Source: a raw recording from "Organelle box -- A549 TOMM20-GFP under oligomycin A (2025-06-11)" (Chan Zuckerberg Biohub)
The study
Live, uninfected A549 human lung adenocarcinoma cells, GFP-tagged at the endogenous TOMM20 (mitochondrial outer membrane), were given oligomycin A (0.5 or 5 µM), which blocks mitochondrial ATP synthase, or the vehicle DMSO, 3 h or 21 h before filming. There are nine fields per condition, one well each; fields of a well may overlap and are not independent replicates.

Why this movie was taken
It is one field of well 03, 5 µM oligomycin A added 21 h before the first frame. It was not chosen for what it shows and may be uneventful. Top left: TOMM20-GFP. Top right: brightfield, one plane. Bottom left: nuclear stain (DAPI channel). Bottom right: merge, GFP green, nuclei magenta. Spinning-disk confocal, 0.349 µm per pixel; only 3 frames, at 21, 22 and 23 h after treatment, so cells can move, divide or detach unseen between frames. GFP is a maximum projection that may not span the cells' whole depth. Fluorescence is reduced in size, with gamma 0.7 and fixed contrast; the brightest parts can saturate. Bleaching, drift and focus are uncorrected.

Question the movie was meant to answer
What do the mitochondria, nuclei and cells look like after 21 h in 5 µM oligomycin A, and does anything change over the next 2 h?

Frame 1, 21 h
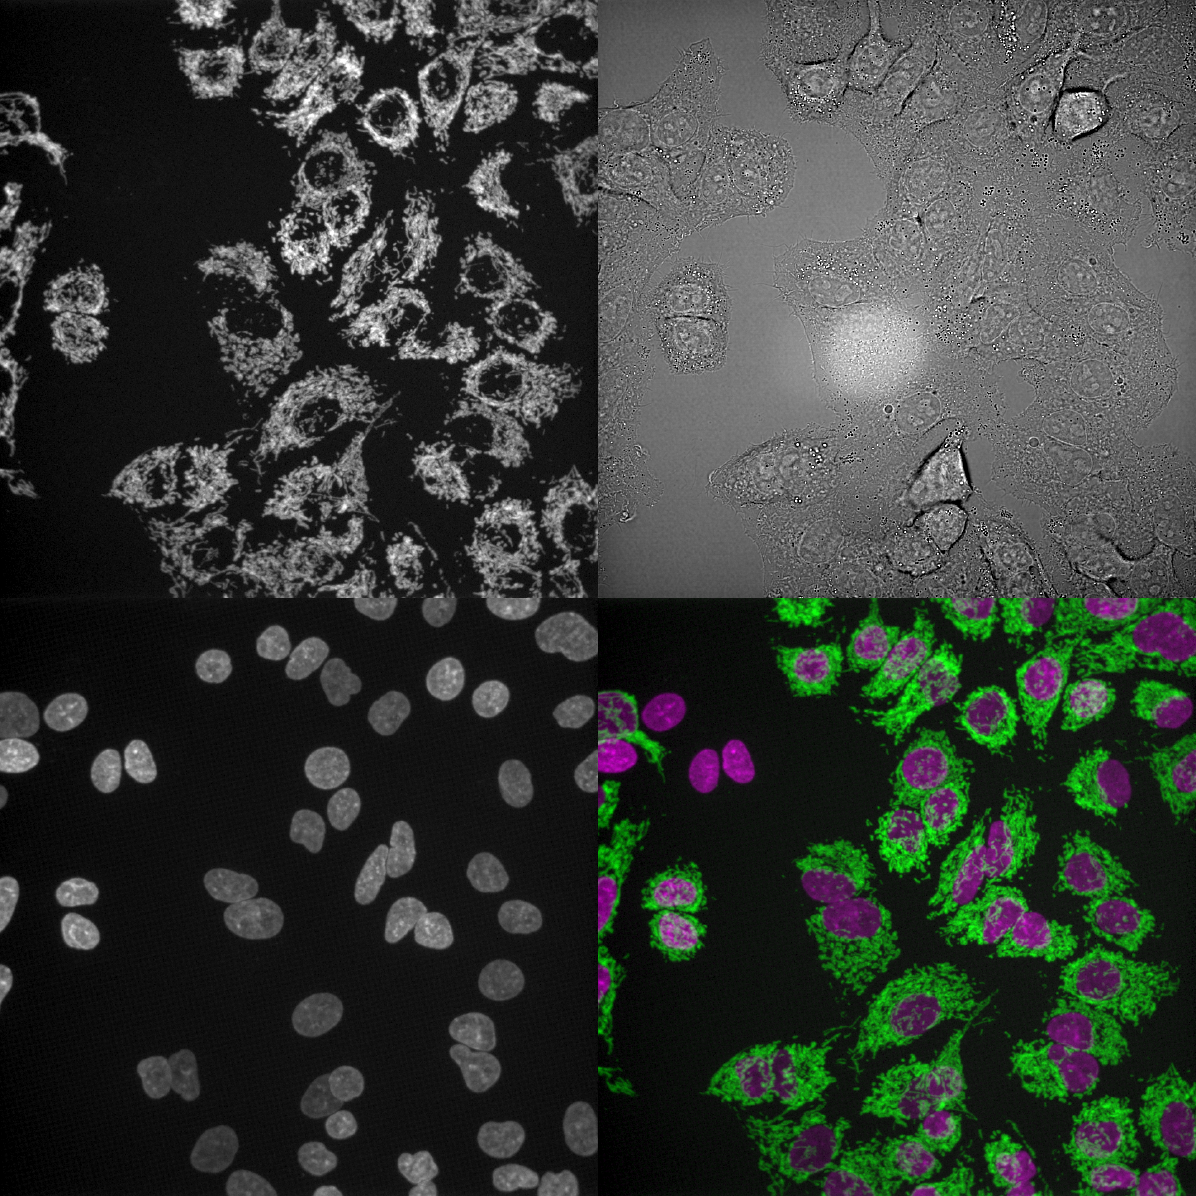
These A549 lung adenocarcinoma cells normally make ATP both by glycolysis and in mitochondria, where respiration pumps protons out and ATP synthase uses their return. Oligomycin A plugs the synthase's proton channel, so respiration slows and cells must lean on glycolysis. TOMM20, a receptor of the outer-membrane import machinery, outlines the mitochondria whether or not they make ATP, so it reports their shape and distribution, not their energy output. The experiment asks how this network and the cells fare under a prolonged block.

After 21 h the population is still largely adherent: most cells are flat and spread in brightfield, a few are compact and thick, nuclei are smooth or lobed, and I see no clear mitotic figures or pyknotic, fragmented nuclei. Glycolysis is probably sustaining them, though cells that died and detached earlier would be missing. Mitochondria crowd around nuclei as short rods and tubules, with looser pieces toward the periphery. In other cells oligomycin can trigger OPA1 cleavage and fragmentation (PMC7914502), but RPE1 cells living on glycolysis were spared the cleavage (PMC4021475). A vehicle field filmed at the same time shows a similar mix of rods and tubules, so this field gives no sign of a strong drug effect on mitochondrial shape. An isolated pair with small, matching nuclei and a straight shared border may be sisters from a recent division. Several nuclei in spread, intact-looking cells lack detectable TOMM20-GFP, probably because those cells do not express the tag, rather than because they lost their mitochondria.

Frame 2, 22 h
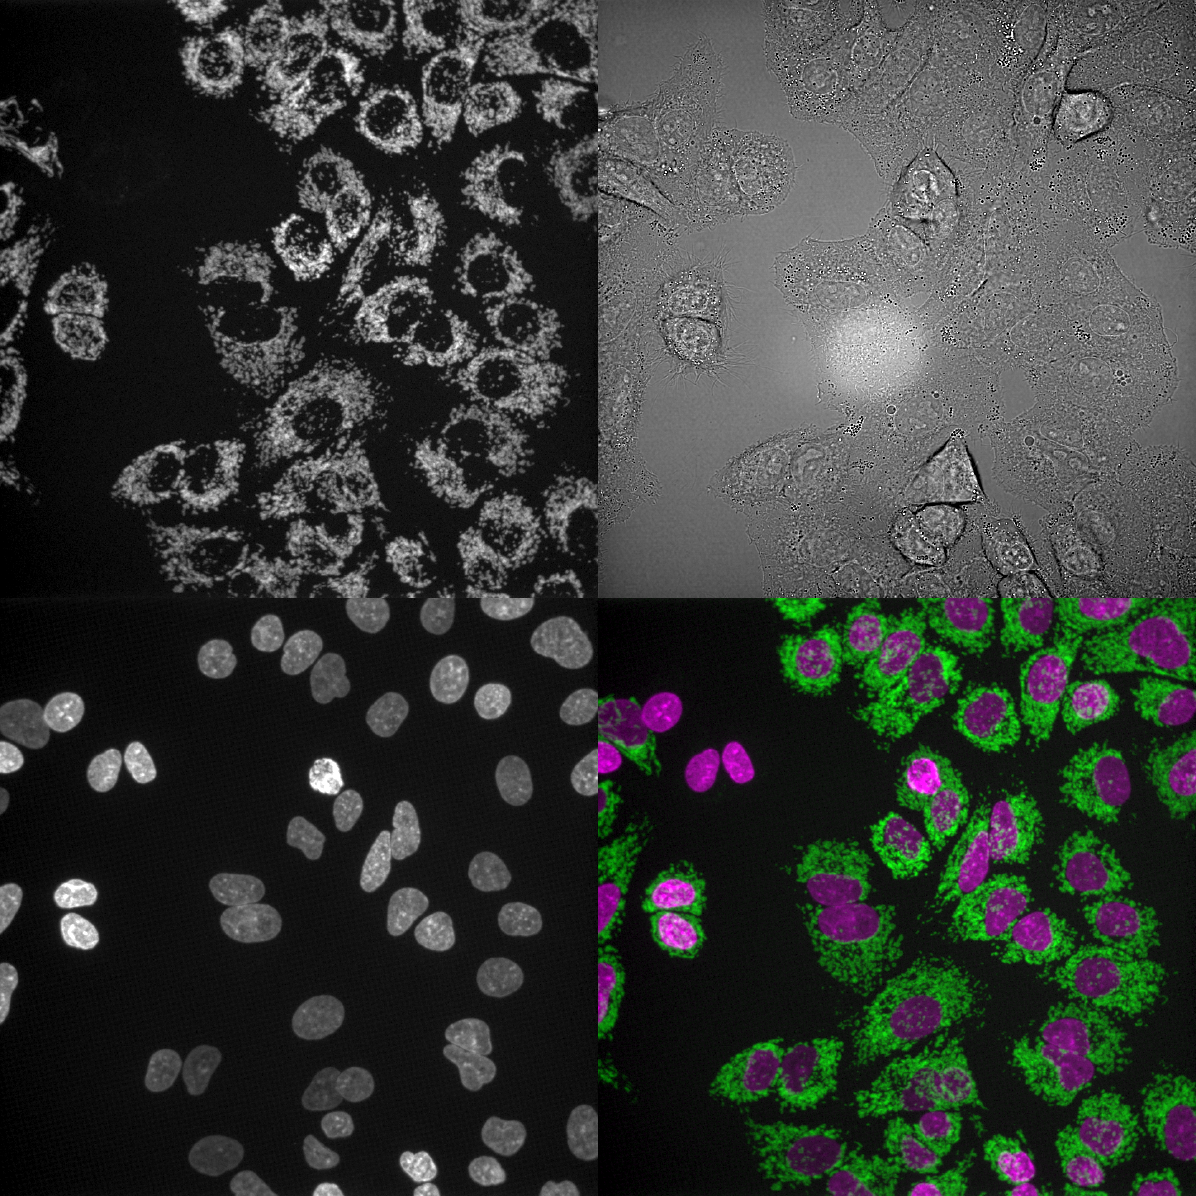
Mitochondria across most cells now look slightly shorter and more granular: rods and strands that reached toward the periphery have given way to small pieces, and mitochondria have withdrawn from the process of a tapered cell low in the field, although its brightfield outline has barely moved. This fits a shift toward fission over fusion. Vehicle-treated cells shift the same way by a similar small amount over their first hour of filming, so oligomycin need not be the cause and imaging stress is a likely shared one. Fewer mitochondria overlie the nuclei, so a focus shift may contribute.

A few cells changed more sharply. The isolated pair has pulled in its margins, leaving radiating retraction fibres, which suggests actomyosin contraction. Its nuclei stain about twice as strongly without shrinking, so they have probably gained dye, through easier entry or weaker efflux, rather than merely compacted their chromatin. Several other nuclei, including those of cells lacking detectable TOMM20-GFP, brighten more modestly. In the central cluster, one cell has become thicker and its large nucleus has shrunk from about 190 to 115 µm², turning very bright and coarsely textured, while its mitochondria remain. Its nuclear outline is still visible in brightfield, so chromatin is condensing inside a nucleus that is probably still enclosed, as in early mitosis or early pyknosis; an hourly gap cannot separate them. Most other cells remain spread with interphase nuclei.

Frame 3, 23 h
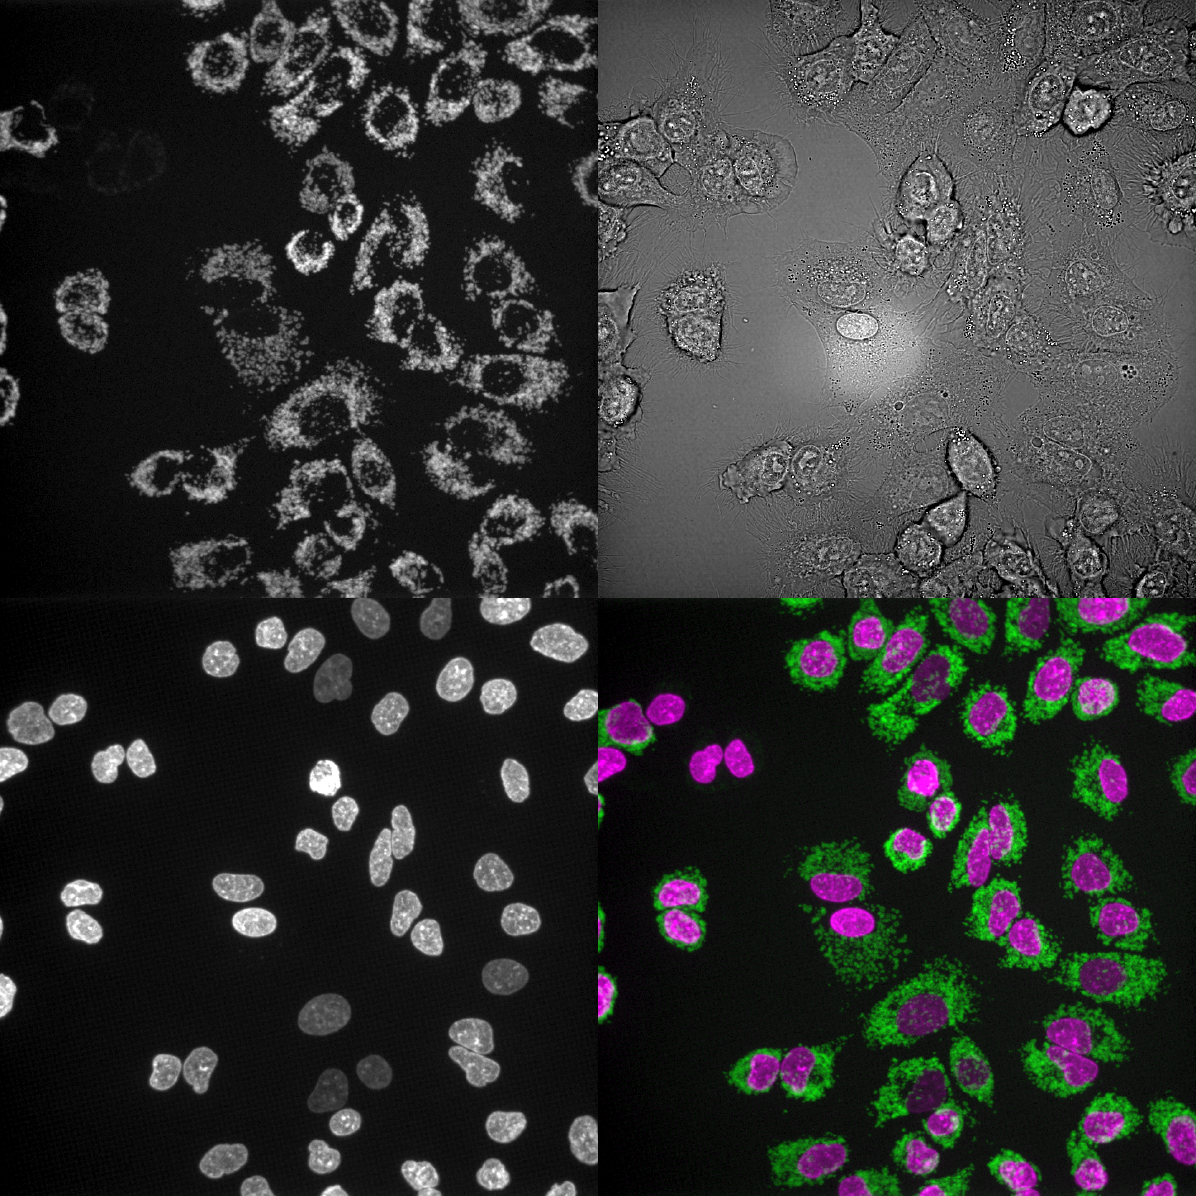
Stress has spread from a few cells at 22 h to most of the field. Cells have pulled in their margins, exposing gaps and retraction fibres, and mitochondria occupy about a quarter less area, drawn closer to nuclei that have mostly shrunk. Actomyosin contraction and loosening adhesions probably drive this. Most nuclei also stain about twice as strongly as at 21 h, far more than their 10-15% loss of area can explain, while about five stay dim and mostly keep their size. A uniform illumination change is therefore unlikely; greater dye entry or failing ATP-dependent efflux probably adds to chromatin compaction.

The lower cell of the central pair is worst off: its nucleus has shrunk by nearly half in area and become smooth-edged and refractile, probably a necrotic-type injury. Its mitochondria are sparse, rounded granules, but they were already short and separate, and their GFP fades little more than in its neighbour, so swelling is not established. Elsewhere mitochondria are mostly short and granular. The cell with the coarse, bright nucleus has neither divided nor formed a metaphase plate, which weakens my mitosis reading. I see no clear apoptotic nuclear fragmentation. Vehicle-treated cells filmed from 3 h after DMSO also retract and gain nuclear stain by their third frame, so this collapse does not require oligomycin; imaging stress is a strong candidate. Vehicle cells filmed from 21 h change less, so added sensitivity from energy depletion remains possible.

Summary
A549 cells make ATP by glycolysis and by mitochondrial ATP synthase. Oligomycin A blocks the synthase's proton channel, so cells must lean on glycolysis. TOMM20-GFP shows the shape and position of mitochondria, not their energy output. At 21 h most cells were still spread, with interphase nuclei and short rods and tubules of mitochondria much like those of vehicle cells, so cells can remain attached this long under the block. By 22 h mitochondria were slightly shorter and more granular, consistent with fission outpacing fusion. The isolated pair had retracted and its nuclei had gained stain without shrinking, and one nucleus in the central cluster had become small, bright and coarse. By 23 h retraction had spread through much of the field, and most nuclei had shrunk by 10-15% and stained about twice as strongly, which points to dye gain beyond compaction. One flat cell had a shrunken, refractile nucleus, probably necrotic-type injury. The cell with the coarse nucleus had not progressed to a metaphase plate, which favours injury over mitosis. Vehicle cells can undergo the same kind of collapse while filmed, so imaging stress probably contributes, with energy failure as a possible sensitiser.

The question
The movie answers the descriptive question clearly, with some limits on fine mitochondrial shape, but does not answer what caused the changes. The 21 h frame shows largely spread cells, smooth or lobed nuclei and mostly perinuclear rods and tubules. The 22 h frame shows more granular mitochondria and the first newly retracted cells; the 23 h frame shows widespread retraction, nuclear shrinkage and stronger staining, and one badly injured cell. Another field of the same well repeats this course. Among the vehicle fields compared, one filmed from 3 h after DMSO retracted and gained nuclear stain just as strongly, whereas one filmed from 21 h changed only mildly, with similar slight shortening of mitochondria. A field in 0.5 µM oligomycin for 21 h declined at least as fast as this one, so severity did not follow dose. The later decline therefore cannot be assigned to oligomycin, and the 21 h state shows no obvious difference from vehicle. One field per comparison well cannot exclude that the drug sensitises cells.

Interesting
First, about five nuclei stay dim at 23 h while neighbours brighten. Most are large and have not shrunk; one smaller one belongs to an elongated, contracted cell. Contraction and dye gain may therefore be separable; efflux or membrane permeability may differ between cells. I am fairly sure of the difference, unsure of its cause. An efflux inhibitor plus an impermeant dye would test it.

Second, the cell with the refractile nucleus remains broadly spread while its neighbours retract, suggesting that it lost function before it could contract. I am moderately sure that it is dying. Minute-scale imaging with an ATP sensor, a membrane-integrity dye and a caspase reporter would order the events.

Third, cells lacking detectable TOMM20-GFP show faint cytoplasmic rims in the GFP channel at 23 h, near the paired nuclei at upper left, barely discernible at 22 h. Their strongly stained nuclei stay dark in that channel, so bleed-through of nuclear dye is unlikely. Autofluorescence, perhaps from oxidised flavins, or weak signal gathered into thicker cytoplasm as the cells retract could explain it; I have low confidence in either. Untagged, unstained cells with and without drug, spectral imaging and reduced light exposure would distinguish these.

